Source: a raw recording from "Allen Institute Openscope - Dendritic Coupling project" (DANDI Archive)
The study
Awake, head-fixed mice, free to run on a wheel, viewed Gabor-patch sequences and natural movies whose patterns were violated in later sessions. Two depths of visual cortex were imaged together to ask whether coupling between apical dendrites and somata depends on how well visual input matches predictions.

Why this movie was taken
It is one unselected excerpt of many recordings across mice, layers and areas, and may be uneventful. Male mouse 634402 (Cux2-CreERT2;Camk2a-tTA;Ai93, 105 days) expresses GCaMP6f in layer 2/3 pyramidal neurons (brighter when calcium rises); primary visual cortex. Left: nominal 48 µm, aimed at apical dendrites, perhaps with upper somata. Right: nominal 175 µm, aimed at cell bodies. A bright cell can ghost at the same spot in the other panel. Blank screen 0 to 9.9 s, then regular Gabor sequences to 42.6 s (four 0.3 s images, 0.3 s blank, every 1.5 s; no violations). Running was mostly near zero, with bouts around 21-23 s (mean 10 cm/s) and 30-34 s (3-5 cm/s). Motion-corrected and denoised by the authors; three raw frames (11.2 Hz) averaged per frame, about 0.27 s apart; fixed contrast set separately per panel. Scale not recorded.

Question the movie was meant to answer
Does fluorescence at each depth change over time, and does any change relate to the visual stimulus, to running or to the other plane?

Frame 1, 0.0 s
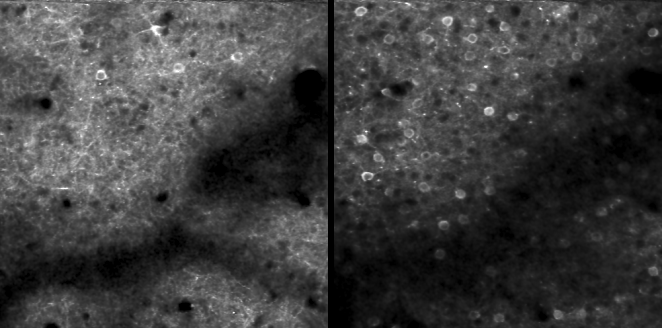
Layer 2/3 pyramidal neurons of mouse primary visual cortex are filmed here at two levels of their vertical architecture. Their somata receive much of the feedforward visual drive, while apical tufts reaching toward layer 1 collect long-range feedback and neuromodulatory input. In other work, backpropagating spikes and local dendritic calcium events link the two compartments. Calcium entering during spikes or dendritic events brightens GCaMP6f within tens of milliseconds and fades over hundreds, so each averaged frame blurs individual spikes. The recording will ask whether Gabor sequences or running shift activity at either depth, and whether the two move together.

The superficial plane is a dense felt of fine processes with a few somata, including one bright cell with radiating processes beside a vessel. The deeper plane holds many ring-shaped somata, because GCaMP6f fills cytoplasm but is largely excluded from the nucleus; small bright puncta between them are probably neurites cut across. Broad dark bands matching across depths are probably shadows of surface vessels, where dimness does not mean silence.

The screen is blank, so this is a pre-stimulus baseline. A few somata look bright and filled, but one frame cannot separate firing from high expression or a cut that misses the nucleus.

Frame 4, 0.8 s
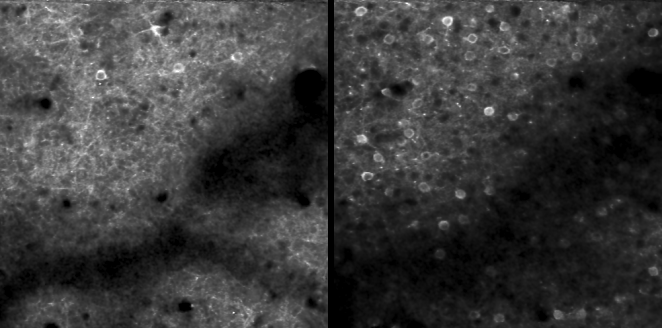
One layer 2/3 neuron in the somatic plane produces a brief calcium transient during the blank screen. Its soma, near the lateral edge of the well-lit tissue, is already raised at 0 s, brightens sharply by 0.3 s, is still raised at 0.5 s and has dropped below its first-frame level by 0.8 s. The cell was therefore firing, or had just fired, as the clip began. The fast rise and sub-second fall suit GCaMP6f after a short spike burst, although spike number cannot be read from it. With no patterned image and almost no running, the burst was probably spontaneous, driven by recurrent or internal input.

A ring appears at the matching spot in the superficial plane at 0.3 s and has nearly gone by 0.8 s. Its soma-like outline and timing make it most likely a ghost of the deep cell, not a dendrite coupled to it.

In the superficial felt, one short process dims steadily from 0 s, possibly the tail of a local or backpropagated calcium signal. Most other cells hold steady, so activity is sparse. Steady brightness in the other bright somata fits expression or resting calcium better than a fresh burst.

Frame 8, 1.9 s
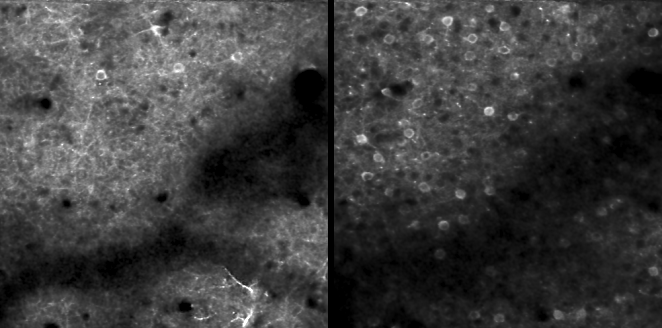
One neuron's dendritic arbor fires up in the superficial plane, with a large calcium rise across several branches at once. Nothing stands out there at 1.1 s and only a hint at 1.3 s. By 1.6 s a thin oblique branch and a thicker stretch beside it are clear, and by 1.9 s they are far brighter, joined by fine side branches. The branches appear to converge near the edge of the field, so they probably belong to one tuft.

A rise still building over roughly half a second suggests repeated spikes backpropagating into the tuft, or a prolonged dendritic calcium event; these frames cannot separate the two. No deep soma brightens with it, but the parent soma may lie outside the imaged plane or field, so this is not evidence of uncoupling. The screen is still blank, so no Gabor onset drove it.

A couple of bright deep somata fade modestly, so part of their earlier brightness was probably decaying calcium, not all expression or resting level.

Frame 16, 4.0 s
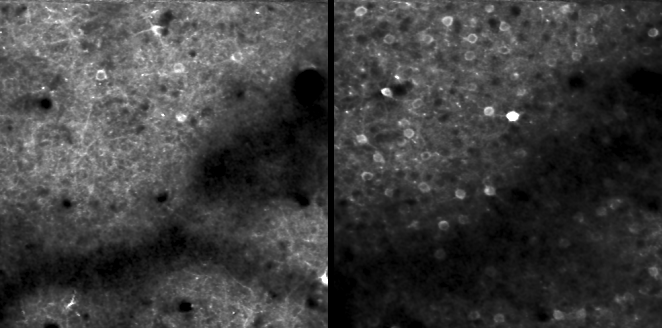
One deep layer 2/3 neuron fires the strongest event so far. Its soma is modestly brighter by 2.7 s, holds through 3.2 s, then jumps past the display limit by 3.7 s and stays there at 4.0 s. That sequence suggests a little spiking followed by an intense burst, though saturation hides the peak. The matching soma-like spot in the superficial plane is most likely its ghost.

Two other deep somata, one with a visible neurite, flare together at 2.1 s and have subsided by 2.7 s, and a soma beside a vessel brightens at 4.0 s. They may share recurrent input, but one coincidence cannot show it.

The earlier tuft event is still strong at 2.1 s and nearly gone by 2.7 s, so its calcium entry had stopped. A structure at the lateral edge instead brightens from 2.1 s and stays bright, while a distant short branched process lights up at 3.7 to 4.0 s. With the screen blank, all this is probably spontaneous.

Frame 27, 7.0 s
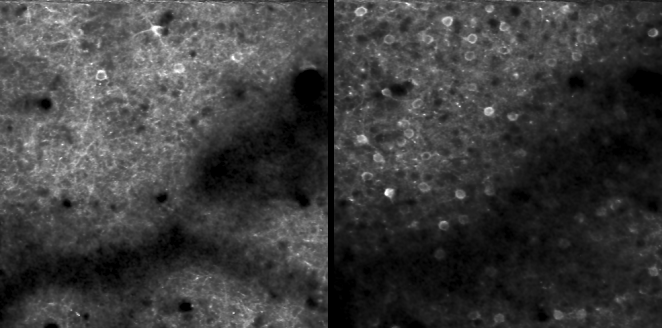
The strongly active deep neuron stops its burst and clears its calcium. Its soma is still very bright at 4.6 s, then fades steadily, and the dark nucleus shows again by 6.4 s. That smooth fall over about two seconds suggests a large calcium load being pumped out, with few added spikes. The matching superficial spot fades too, supporting the ghost reading.

Other deep cells take brief turns. The soma beside the vessel has dimmed by 4.6 s, when a lower soma with a neurite peaks before fading by about 6 s. A small structure beside the burst cell flares at 4.6 s and shrinks to a punctum, perhaps a neurite or the edge of an out-of-focus soma. At 7.0 s a previously faint soma flares abruptly.

Superficially, the branched process is dark by 4.6 s, just as short oblique dendritic segments flash for under half a second, and the lateral-edge structure fades. Both planes are then quieter around 5.9 to 6.4 s. With the screen blank, this is sparse, probably spontaneous firing; no soma can be paired with a dendrite.

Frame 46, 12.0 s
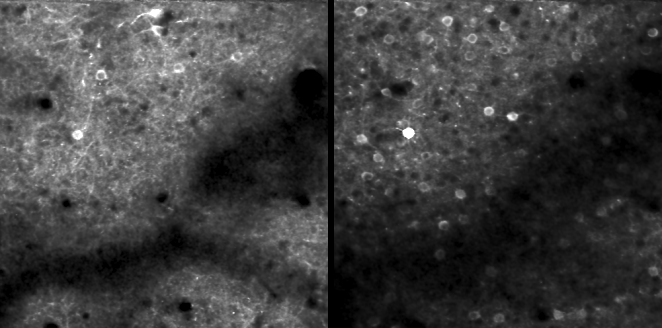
The Gabor sequences begin at 9.9 s, and a few layer 2/3 neurons fire strongly soon after, while most somata hold steady. One deep soma, dim at 9.6 s, is raised by 10.4 s, past the display limit by 10.7 s and falling at 12.0 s. By then a second, a faint ring at 11.2 s, has saturated and its proximal dendrites are visible. Neither is new: the first is the cell that burst at 4.0 s and the second one of the pair that flared at 2.1 s, both under the blank screen. Sparse visual drive remains possible, but these neurons also burst without it; repeated sequences are the test. Another deep cell had flared by 9.6 s, before the stimulus, and the 7.0 s transient had decayed by 8.6 s.

Superficially, soma-shaped spots matching both burst cells are probably ghosts. At 12.0 s, however, a compact body beside the vessel also saturates, with dendrites extending to either side, and a broken line of segments lights up. The line runs toward the second burst cell's position, but it also continues the curve of the dendrite leaving the vessel-side body. Either could be its parent. Running stays near zero, so locomotion is an unlikely driver.

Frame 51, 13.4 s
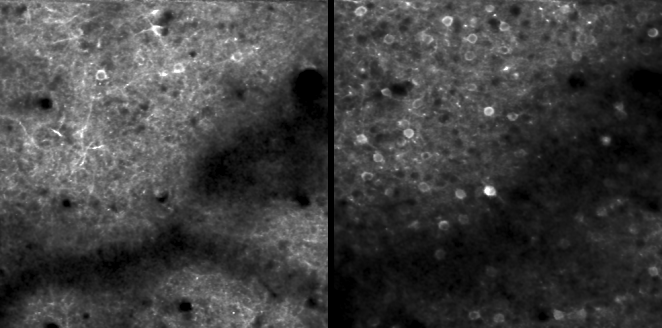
The second burst cell stops firing and clears its calcium, while other layer 2/3 neurons take over. Its soma stays near saturation through 12.6 s, but its unsaturated superficial ghost already fades from 12.0 s, and by 13.1 s its dark nucleus shows again. The broken superficial dendritic line follows a different course, growing until 12.3-12.6 s and fading by 13.7 s. A thin apical branch of this soma would be expected to clear no later than the cell body, so the lag weakens that pairing. The body beside the vessel dims more slowly, although its side dendrites are nearly dark by 12.6 s.

A blurred spot under the vessel shadow peaks at 12.8 s. The deep soma that fired at 4.8 s under the blank screen flares again at 13.1 s and brightens further by 13.4 s, close to the nominal 12.9 s sequence onset. Neither earlier burst cell repeats at the matching phase of the next sequence, so these bursts are not reliably driven by each Gabor sequence, though weak or adapting responses remain possible.

Superficially, a branched arbor and separate oblique segments light up from 13.1 s. The arbor lies near the second burst cell's position, but that soma is already quiet, so another neuron or local dendritic calcium entry is more likely. Running is still near zero.

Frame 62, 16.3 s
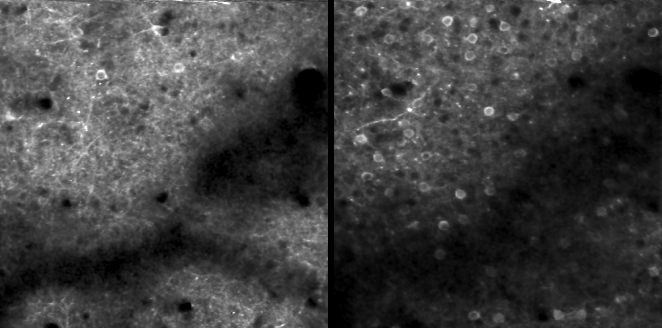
Activity in layer 2/3 passes to new neurons, with neither recent deep burst cell repeating. The soma that saturated at 13.4 s is much dimmer by 13.9 s and near its starting level by 14.5 s, and the superficial arbor and oblique segments fade with similar timing. Another deep soma brightens at 14.5 s, near the nominal 14.4 s Gabor onset, saturates at 15.0 to 15.3 s and is almost cleared by 16.3 s without flaring again after the 15.9 s onset. One response per cell argues against reliable drive by every sequence.

During that burst, a forked superficial process beside the vessel shadow lights up at 15.0 to 15.3 s and fades by 15.8 s. It lies well lateral to the soma, so the overlap does not establish a parent cell. On the opposite lateral edge a larger superficial structure with short branches rises from 15.3 s and holds a plateau to 16.3 s, suggesting sustained calcium entry.

At 16.3 s, a long, beaded neurite in the somatic plane brightens abruptly along its length, with puncta nearby. It could be a dendrite or axon carrying spike-driven calcium; no soma brightens visibly with it. It runs toward the same edge as the superficial plateau structure but rises later, so a link is only possible. Running remains near zero.

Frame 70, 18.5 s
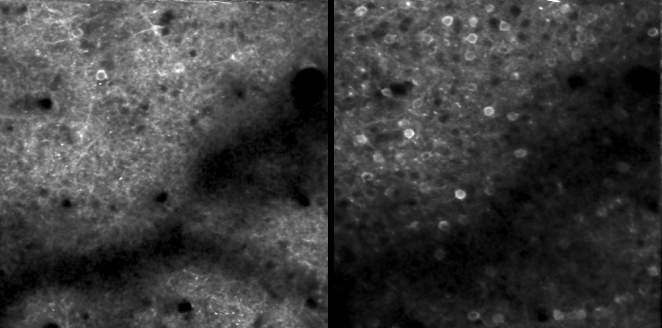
Three deep layer 2/3 somata become active close together, while most of their neighbours hold steady. Between 17.7 and 18.2 s, two well-separated cells brighten sharply and a third, at the margin of the vessel shadow, emerges from near invisibility; all remain raised at 18.5 s. The central one is the cell that saturated at 12.0 s. Their rise falls within the sequence that began nominally at 17.4 s, after its first image, so a later Gabor or shared recurrent input could be responsible. The three did not flare together in earlier sequences, however, so chance coincidence remains possible. Running is near zero.

The long deep neurite peaks at 16.6 s, then fades along its whole length, leaving a faint trace by 17.7 s. That suggests a brief, shared calcium rise along one process, with little further spiking. A compact star-like structure and a soma near the lower edge flare separately at 17.4 to 17.7 s and have faded by 18.2 s.

In the superficial plane, the plateau structure at the edge where the neurite ran dims from 16.6 s and is faint by 17.1 s. No clear dendritic event accompanies the three somata. Their apical branches may simply lie outside this plane.

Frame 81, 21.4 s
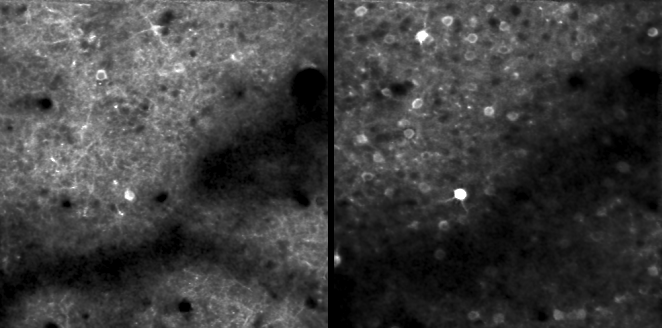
The trio active at 18.5 s disperses, and other layer 2/3 neurons burst in turn. The shadow-margin cell is quiet by 18.7 s and the lower cell by 19.3 s, but the central cell dips and fires again at 19.0 s, close to the 18.9 s sequence onset, before dimming by 19.5 s. The group's synchrony therefore does not repeat. The lateral-edge soma that burst at 0.3 s flares again at 19.5 s, with another in the vessel shadow, followed by two widely separated cells at 20.3 s. Most of these flares decay within about a second.

The trio's lower cell brightens again at 20.9 s and saturates by 21.1 s with its proximal dendrites visible. A soma at the lateral edge of the lower shadow has already risen from 20.6 s; an upper soma saturates at 21.4 s and a third brightens modestly. Running averages only about 1 cm/s until 21.3 s, so these bursts begin before, or at most as, the run starts. Arousal preceding movement could raise cortical gain, but most neighbours stay steady and similar bursts occurred at rest.

Superficial soma-like spots matching both saturated cells are probably ghosts. Short segments near one may be ghosted dendrites, but those farther away suggest separate dendritic calcium rises whose parent cells are unknown.

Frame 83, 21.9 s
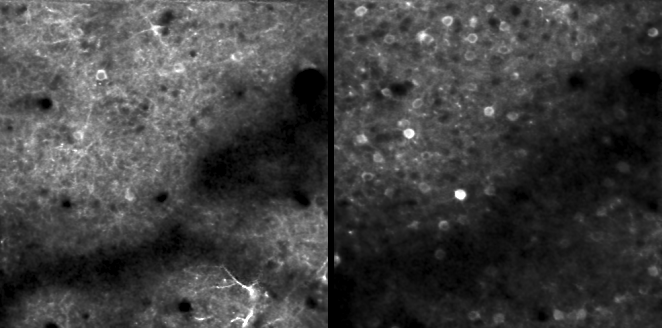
One layer 2/3 neuron's superficial arbor undergoes the largest dendritic calcium event so far, and it is the same arbor that fired under the blank screen at 1.9 s. The same trunk, junction and finer branches, inconspicuous at 21.4 s, light up together by 21.7 s and are about half as bright again as at rest by 21.9 s. So widespread a rise suggests backpropagating spikes or a broad dendritic calcium event; in layer 5 neurons of this area, tuft signals are likewise dominated by widespread, highly correlated transients (PMC6974354). No deep soma flares at the matching position, so this is not a ghost, and its parent soma remains unidentified. The lateral-edge structure also starts to brighten a frame later, the same order as at 1.9 to 2.1 s, so the two may share a parent or an input.

The onset falls around the end of the last Gabor image and during running. Arousal may have contributed, but the arbor's first event came at rest with no Gabors, so neither is required.

Deep down, the upper burst cell fades by 21.9 s. The lower stays saturated, but its neurites and superficial ghost dim, so its calcium is probably already falling. The central soma that saturated at 12.0 s begins to rise at 21.7 s and flares at 21.9 s, with a faint matching ghost.

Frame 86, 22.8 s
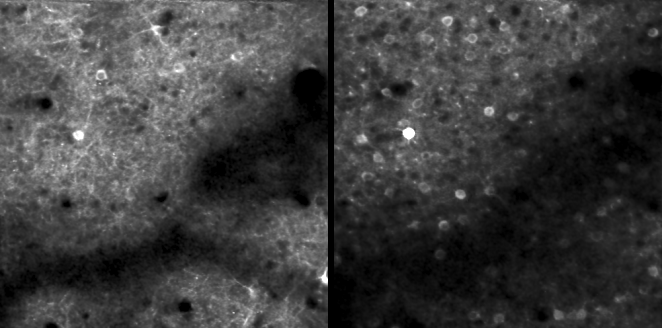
The central deep soma takes over as the running-period burst cells clear their calcium. Already rising at 21.7 s, it is past the display limit by 22.2 s, showing proximal dendrites, and stays saturated through 22.8 s. Because the rise began before the nominal 21.9 s sequence onset, that sequence did not start it; late responses to the preceding images, recurrent input or running-related excitability remain possible. Its superficial match brightens in step as a compact, soma-like spot, again probably a ghost. The broken superficial line that lit when this cell burst at 12.0 s stays dark throughout, which argues against it being this cell's apical branch. The upper cell is back to baseline by 22.8 s, and the lower recovers its ring shape, confirming that its calcium was falling.

The large superficial arbor also shuts down. By 22.5 s its thin branches keep about a quarter of their peak rise and the trunk half, but the junction keeps three quarters, perhaps because thin dendrites clear calcium faster. The lateral-edge process instead thickens into a saturated body by 22.2 s and stays bright. This repeats the order seen at 1.9 to 2.7 s, so the two structures are probably linked, as one neuron or through shared input. Nearly all other deep somata hold steady despite running.

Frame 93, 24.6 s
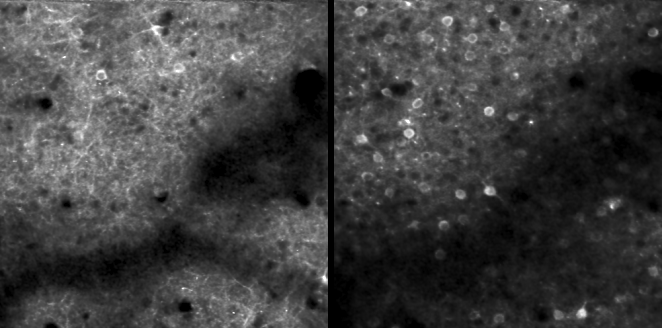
The central burst cell stops firing and slowly clears its calcium. Its soma stays saturated through 23.8 s, but its superficial ghost fades from 23.0 s, so calcium was already falling beneath the display limit. The ring shape returns by 24.1 s, then the soma levels off through 24.6 s, perhaps held up by a few added spikes. It does not burst afresh in the sequence starting nominally at 23.4 s, weakening the case for reliable visual drive. The decline coincides with the run's end, but one coincidence cannot establish an arousal effect.

Other deep neurons become active late in that sequence. At 24.4 s a soma near the lower edge and a compact, irregular structure beyond the vessel shadow brighten. At 24.6 s the shadow-margin soma that fired at 4.8 and 13.4 s flares with its neurites visible, as does a small body beside the central cell. Late Gabor images or recurrent input could contribute.

Superficially, a short segment near the radiating cell lights briefly at 23.3 to 23.6 s. The lateral-edge body fades until 24.4 s, then starts to brighten again at 24.6 s. No broad dendritic event accompanies the new somatic flares.

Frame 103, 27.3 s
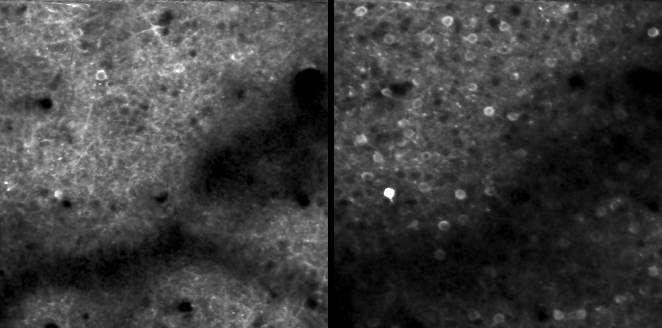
Three deep layer 2/3 neurons burst in succession, and the large superficial arbor fires for a third time. The shadow-margin soma, already raised at 24.6 s, saturates with neurites visible by 25.2 s; its rise began before the nominal 24.9 s sequence onset, so that sequence did not start it. As it declines at 26.0 s, a neighbouring soma, the lower burst cell of 21.4 s, peaks and largely subsides by 26.5 s. Their order could reflect recurrent drive, but may be chance. The soma that flared at 7.0 s, a dim ring at 26.5 s, brightens by 26.8 s and saturates with a short proximal process at 27.3 s. This falls within the 26.4 s sequence, but it also fired under the blank screen.

The arbor relights more weakly at 26.2 s, again from trunk and junction, and is dark by 26.8 s. The lateral-edge body has been bright since 24.9 s and fades with it. The lower-edge soma, which lies roughly beneath the trunk, fires at 24.6 s and again at 25.7 s, but it was steady during the arbor's two earlier events, so it is not a reliable partner.

Superficial spots matching the first and third burst cells are probably ghosts. Short segments far lateral to the third also light at 27.3 s, parent unknown. Running has stopped, so such events do not require locomotion.

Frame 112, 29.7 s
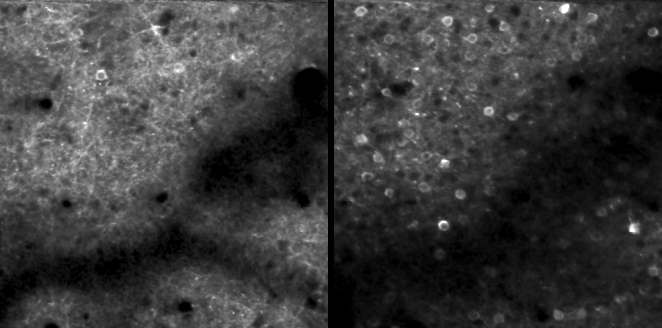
A loose group of deep layer 2/3 neurons becomes active within about a second as the previous burst cell falls quiet. That cell's soma dims from 27.8 to 28.1 s, brightens again to 28.6 s, probably from added spikes, and is a faint ring by 29.7 s. Its superficial match dips and recovers in step, as expected of a ghost.

The group's onsets are staggered. A soma near the field edge, which also fired at 15.3 and 20.6 s, leads from 28.9 s and peaks at 29.2 s. By 29.4 s a central soma has flared, a cell beyond the vessel shadow is rising with its process visible, and a neighbour of the first cell has brightened. By 29.7 s that neighbour saturates while the first cell dims, and a soma near the shadow margin joins in. The central cell and the cell beyond the shadow had both burst before the Gabors began, at 8.3 and 9.9 s. The first two rises precede the nominal 29.4 s sequence onset, so that sequence did not start them. Shared recurrent input, late responses to the preceding images, or arousal just before the running bout remain possible.

Superficially, a short process near the lateral edge lights at 27.8 s and again at 28.9 s, but no broad dendritic event accompanies the somatic group.

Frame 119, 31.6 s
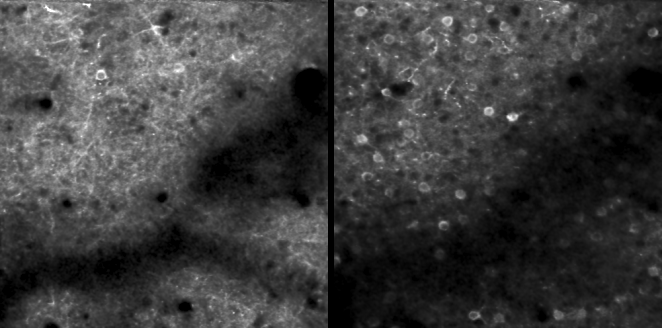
The late-29 s group stops bursting and clears its calcium, then different layer 2/3 cells and processes become active. The central soma and the upper field-edge soma fade by 30.2 s, while the cell beyond the vessel shadow declines more slowly and is faint by 31.1 s. Running starts around 30 s and the next sequence nominally at 29.4 s, yet neither sustains these bursts.

After the nominal 30.9 s onset, the soma beside a small vessel and one near the shadow margin both brighten at 31.3 s; the first dims by 31.6 s as the second peaks. Both are old acquaintances: they last fired at 4.0 s and at about 11 s respectively, and both were active under the blank screen. At 31.6 s, winding, beaded neurites in the somatic plane light abruptly, perhaps from spike-driven calcium in dendrites or axons. A superficial segment at a matching position may be their ghost. Strong superficial branches at the field edge lack an obvious deep match, so a separate dendritic event is more likely. The background felt also begins to brighten in both planes, which suggests that many fine processes are becoming active together. Gabor drive or running-related arousal could contribute, but similar local events occurred without either.

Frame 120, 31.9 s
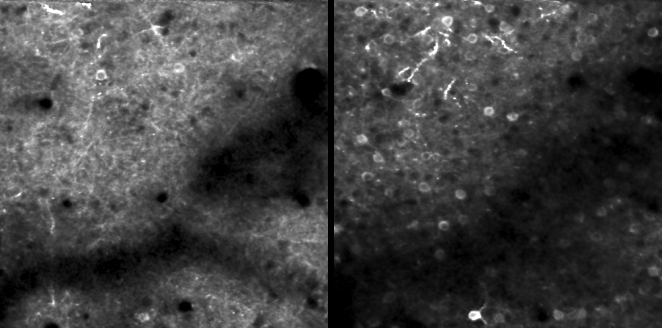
A neuron's dendrites in the somatic plane undergo a strong, widespread calcium rise. The beaded neurites that had just lit by 31.6 s are now thick and saturated, and several more segments have joined them. Many seem to radiate from near the field edge, so they probably belong to one cell whose soma lies beyond the field or at another depth; the ring-shaped soma among them stays steady. Their thickness and knobbly, spine-like outline favour dendrites over axons. So broad a rise suggests backpropagating spikes, although a dendritic calcium event remains possible.

The superficial field-edge branches intensify at the same time. They could be the same neuron's upper dendrites, the best coupling candidate so far, but continuity is unseen. One superficial segment again matches the thickest deep branch, favouring a ghost.

The surrounding felt joins in: between 31.1 and 31.9 s its signal climbs roughly 4 to 7% across most of both planes, far beyond the bright branches. Many fine axons and dendrites are therefore probably active together. This comes over a second into slow running, so arousal is a candidate, although a small focus change cannot be excluded.

Separately, the lower-edge soma that fired at 20.3 s bursts with its processes visible, while the shadow-margin soma dims. All this falls near the nominal last Gabor image, so no influence can be isolated.

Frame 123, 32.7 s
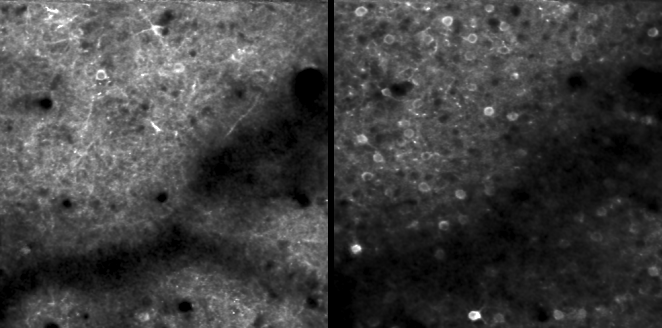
The widespread dendritic event in the somatic plane ends quickly. Its branches dim together by 32.1 s and are faint traces by 32.4 s, as expected if calcium entry stopped everywhere at once and thin dendrites cleared their load fast. The superficial segment matching the thickest branch fades too, supporting the ghost reading. The superficial field-edge branches also dim, but finer branches beside them light by 32.4 to 32.7 s. This divergence weakens the single-neuron coupling idea, though local dendritic calcium entry remains possible. The diffuse rise outlasts the dendrites: the superficial felt stays near its peak through 32.7 s while the deep felt declines, so fine processes near the surface stay active longer.

Other superficial processes become active by 32.4 s: a short forked segment, a second short process and a long, thin neurite along the vessel shadow. Deep down, a soma near the lateral edge flares at 32.4 s and saturates by 32.7 s, with a faint superficial ghost. The lower-edge soma stays bright while its processes fade, so its calcium is probably falling. These onsets fall around the nominal 32.4 s sequence onset during slow running, too close to establish visual drive.

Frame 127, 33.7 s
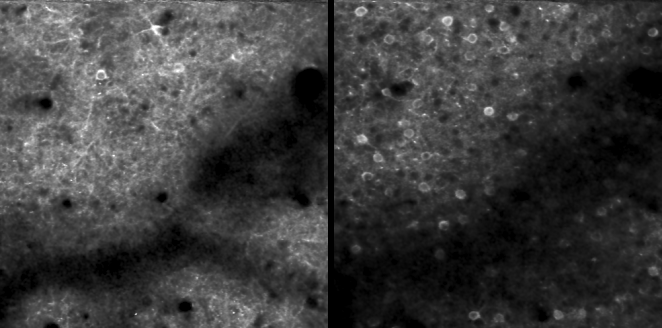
Layer 2/3 falls into a lull as the last active cells and dendrites clear their calcium. The lateral-edge soma, saturated at 32.7 s, is already dimmer by 32.9 s and a faint ring by 33.7 s, so its burst was brief. The lower-edge soma stays very bright through 32.9 s, then regains its dark nucleus by 33.2 s, confirming that its calcium was falling.

Superficially, the long neurite along the vessel shadow, the forked segment and the field-edge branches all fade, mostly by 33.2 s, as thin processes would once calcium entry stops. One punctum beyond the shadow lights at 32.9 s and is gone by 33.5 s, perhaps a single spine, bouton or cross-cut neurite. Deep down, a small structure among the upper somata brightens at 33.2 to 33.5 s and subsides, with no clear dendritic partner.

This quiet spans most of the 32.4 s Gabor sequence and continued slow running, so neither is sufficient to sustain bursting in these cells.

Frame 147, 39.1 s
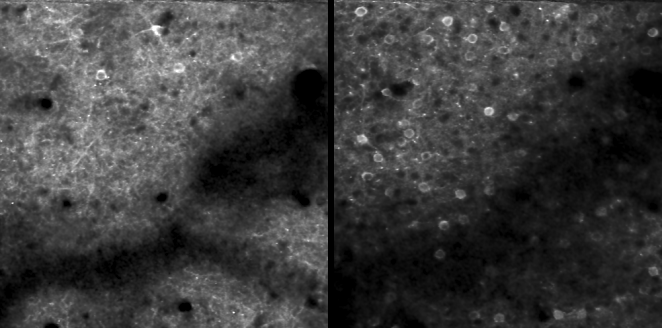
Layer 2/3 stays unusually quiet, with only brief, small events as running ends. By 34.5 s the deep lateral-edge soma that burst at 32.7 s brightens again, as do an oblique superficial dendritic segment and a short process nearer the vessel shadow. The soma and short process have largely subsided by 35.6 s, and the segment soon after. The same two superficial segments had also lit with this soma at 32.4 to 32.7 s, so the coincidence has now repeated. That hints at a shared input or state, but the structures lie far apart and two coincidences do not pair them.

A deep soma in the shadow rises from 36.7 s, peaks about half above baseline at 36.9 s and is back down by 37.5 s. A process at the deep plane's upper edge roughly doubles its signal at 36.7 s and clears by 37.5 s. Superficial puncta also come and go at 37.2 to 38.3 s, possibly active boutons or spines rather than whole-dendrite events.

Several Gabor sequences pass without widespread or regularly repeated bursts, further weakening the case for reliable visual drive. The cells remain capable of firing, so the lull probably reflects weak network drive rather than lost signal.

